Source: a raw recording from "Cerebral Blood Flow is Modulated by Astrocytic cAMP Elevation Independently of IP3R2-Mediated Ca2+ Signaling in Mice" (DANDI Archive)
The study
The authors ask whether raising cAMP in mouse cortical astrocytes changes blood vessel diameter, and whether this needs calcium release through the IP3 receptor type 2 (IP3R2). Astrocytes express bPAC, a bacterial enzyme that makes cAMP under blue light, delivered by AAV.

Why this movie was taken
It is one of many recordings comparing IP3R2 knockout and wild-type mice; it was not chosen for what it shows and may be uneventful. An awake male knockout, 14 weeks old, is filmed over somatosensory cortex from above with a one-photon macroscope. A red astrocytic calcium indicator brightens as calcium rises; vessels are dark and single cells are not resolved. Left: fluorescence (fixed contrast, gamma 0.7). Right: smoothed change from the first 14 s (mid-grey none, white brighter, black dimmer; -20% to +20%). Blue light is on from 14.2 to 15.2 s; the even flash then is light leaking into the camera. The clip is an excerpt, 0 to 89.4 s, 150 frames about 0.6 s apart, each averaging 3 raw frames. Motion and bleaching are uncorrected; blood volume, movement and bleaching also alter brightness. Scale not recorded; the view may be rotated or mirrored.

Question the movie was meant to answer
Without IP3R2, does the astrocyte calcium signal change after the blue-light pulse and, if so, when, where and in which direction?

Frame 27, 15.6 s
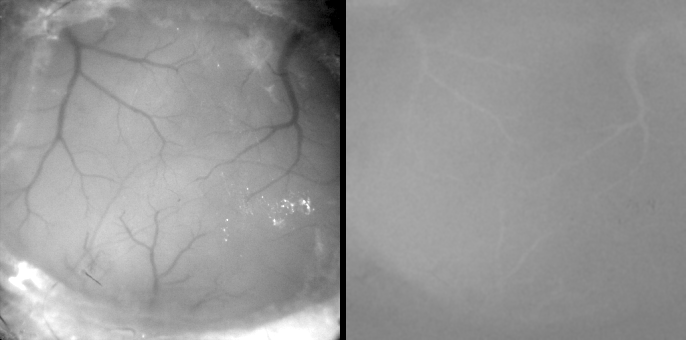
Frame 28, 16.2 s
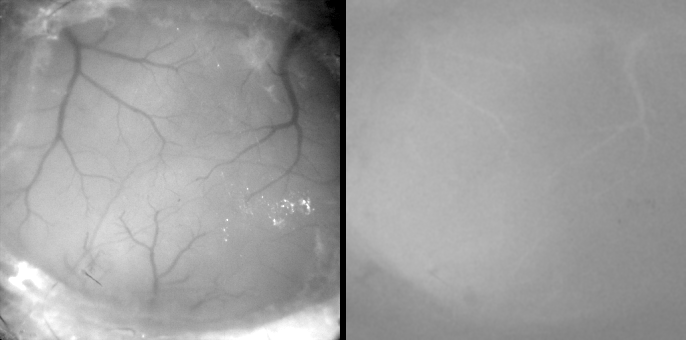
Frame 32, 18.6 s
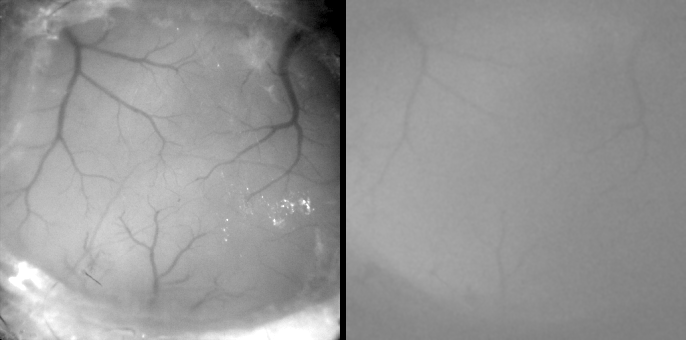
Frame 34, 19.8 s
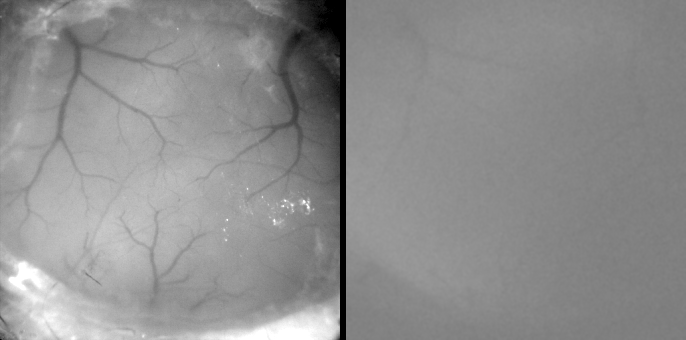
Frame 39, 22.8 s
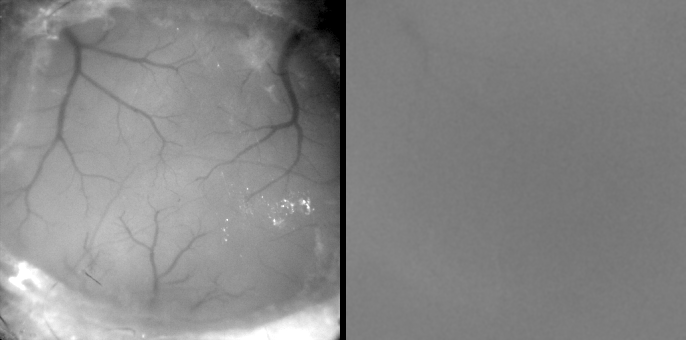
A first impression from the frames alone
Indicator signal rises without IP3R2 and keeps growing after the blue light is off. Seen: tissue is about 5-6% above baseline at 15.6 s and 8-9% at 16.2-16.8 s, against swings of about 1% before the pulse, and is near baseline by 22.8 s. It rises in step, with no focus or front. Known: IP3R2 is the main IP3-gated release channel in astrocytes, so a large residual rise would need another route, such as membrane entry or another store. Inference: growth in the dark argues against light leak and simple decay of a photoactivated indicator. A slow photoproduct, capillary emptying or a sensory response to the flash are not excluded by this growth alone.

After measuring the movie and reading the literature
Brief local glow after blue light without IP3R2
In four of four recordings from three mice lacking the main calcium-release channel of astrocytes, a red calcium indicator brightens in one patch of cortex, keeps brightening for about 1-2 seconds after a blue pulse ends and fades over about eight seconds, but the one normal mouse shows the same early glow and no recording lacks the light-driven enzyme, so calcium is not proven.

The test that would decide the cause cannot be run: no recording here lacks bPAC, the light-driven enzyme, and no calcium-insensitive red reference exists. What follows is an observation with an open cause.

Astrocytes in this mouse lack IP3R2, thought to carry most of their calcium release. After a one-second blue pulse the red indicator still rises. By the left vessel tree it is up 5.2% at 15.6 s, 8.2% at 16.8 s, and back at baseline by 22.8 s; by the right tree it peaks at 3.7%. Pixels peak within two neighbouring frames (16), so no spread is resolved at 0.6 s.

The growth in the dark holds in five of five pulse movies: four knockout recordings from three mice, and one wild type. In the unsmoothed left panel, on pixels that never clip, the bright-minus-dim difference is at 0.57-0.77 of its peak in the first dark frame; the next step is 4.2-7.8 times the quiet-step SD, though in the wild type it barely exceeds the largest quiet step (36). Display smoothing, frame averaging and excerpting cannot make this. Some bone is almost flat but other edges rise by 1-4% (29). The same mouse's startle movie lacks the pattern, and an injected copy of the response would have stood out (36).

The wild type shows the same early rise, so it is not caused by losing IP3R2. Its local signal also stays at 2.0% from 22.2 to 29.4 s, against at most 0.54% in the knockouts (36): a lead from one moving recording.

What is it? Some red indicators brighten in blue light without calcium (17, 32, 35), and this group has used RCaMP1.07 (31). R-GECO1's published single decay, 0.56-1.01 s (35), is rejected in five of five (36). That supports the reader's argument against leak and simple photoactivation. But a test made for this check went the other way: a slower bright state plus a dimmed state recovering in one second fits all four knockout recordings (R2 0.96-0.98; 36). The slow state is assumed, yet growth in the dark alone does not exclude photochemistry, as the reader warned. Vessels brighten slightly relative to tissue at first and then darken (16), so blood volume is not excluded either.

I put a bPAC-driven, IP3R2-independent calcium rise at about 40%, photochemistry at 35%, and optical, pH, thermal and arousal effects at the rest. The nearest opened paper, PMC3586699, has a fast blue-light artefact of R-GECO1; new here are the delayed growth and several-second decay in mouse cortex. The source paper could not be read (21, 22) and probably plots knockout calcium, so 'not found in print' covers only readable text.

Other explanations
1. Indicator photochemistry, about 35%. For: blue-locked in 5 of 5; similar patch (map correlations 0.77-0.98); known for mApple-based indicators (17, 32, 35). Against my reading, run for this check: a slow positive state (2.2-3.3 s) minus a state recovering in 1.01 s reproduces growth and decay in 4 of 4 knockout recordings (R2 0.96-0.98; wild type 0.74). R-GECO1 does dim when calcium-bound and recovers in about 1 s (35), but the slow state is assumed, not published in what I read, and three free parameters fit 19 points. Against it: amplitude differs twofold between two recordings of one mouse (16.2 v 8.5%, 29), though light power or position may differ.

2. Blood-volume or other optical change, about 10%. No haemoglobin measure. Growth is local, and vessels become darker relative to tissue at 17.4-19 s (to -1.4%, 16), not what emptying suggests, but the index is ambiguous. In frames 27-28 main-movie vessels are slightly brighter than tissue (0.3, 0.2; 16), which fits brief narrowing.

3. cAMP- or light-driven pH, heating or neuronal effect, about 10%. Not tested.

4. Arousal by the flash, about 5%. Against: local patch, nothing similar in the startle movie (times unknown, 2 s averaging, detrended).

Motion: negligible in the main movie, visible in 084 and 077 (16).

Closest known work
Nearest opened: PMC3586699 (13, 35). R-GECO1 brightens by about 50% without calcium after 1 s of 488 nm light and decays with a 0.56 s constant; calcium-bound protein dims by about 40% and recovers in about 1 s; worms gave a false signal without retinal. Same: blue-evoked red rise. Left as new: growth after light-off, several-second decay, mouse cortex without IP3R2.

PMC4846379 (opened, 17, 27, 30): jRGECO1a and R-CaMP2 rise transiently without calcium in blue light; jRCaMP1a does not.
PMC13167472 (opened, 20, 32): RCaMP3 rises by up to 0.43 with 470 nm pulses, then decays.
PMC6981284 (opened, 31): same group, RCaMP1.07 in astrocytes; no bPAC passage found.
PMC10487464 (opened, 28): blue light on a Gq receptor in astrocytes gives about 30 s of calcium; different actuator.
PMC12554215 (opened, 25): a red-light cyclase in astrocytes raises blood flow; no matching calcium trace in the passages read.
PMC5290324 (abstract only, 33): light alone dilates vessels in naive mice, without exciting neurons or astrocytes.
PMC12260423 (source): tried, not readable.

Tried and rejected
Display, smoothing or averaging: growth remains in the unsmoothed left panel on unclipped pixels (36). Averaging three 0.2 s frames blurs timing but cannot turn a decay into a rise; temporal smearing of the flash would raise frame 27, not lower it. The 89 s excerpt cannot create the effect.
Lasting leak or camera offset: bottom-right bone nearly flat (29), though other edges rise somewhat.
Motion: rejected for the main movie (16).
Uniform change: rejected; the local difference grows (29, 36).
R-GECO1-like single decay: rejected, R2 -0.31 to -7.0 (36). Two-state photochemistry: NOT rejected.
Leak map as dose map: inconclusive, r = 0.46, 0.73, 0.55, 0.27, -0.08 with a partly saturated map (12). The patch centre differs in 106, so neither light spot nor expression site is established.
Vessel regression: too weak (quiet r = 0.20, 16).
Startle movie as a null: passed its positive control (36).

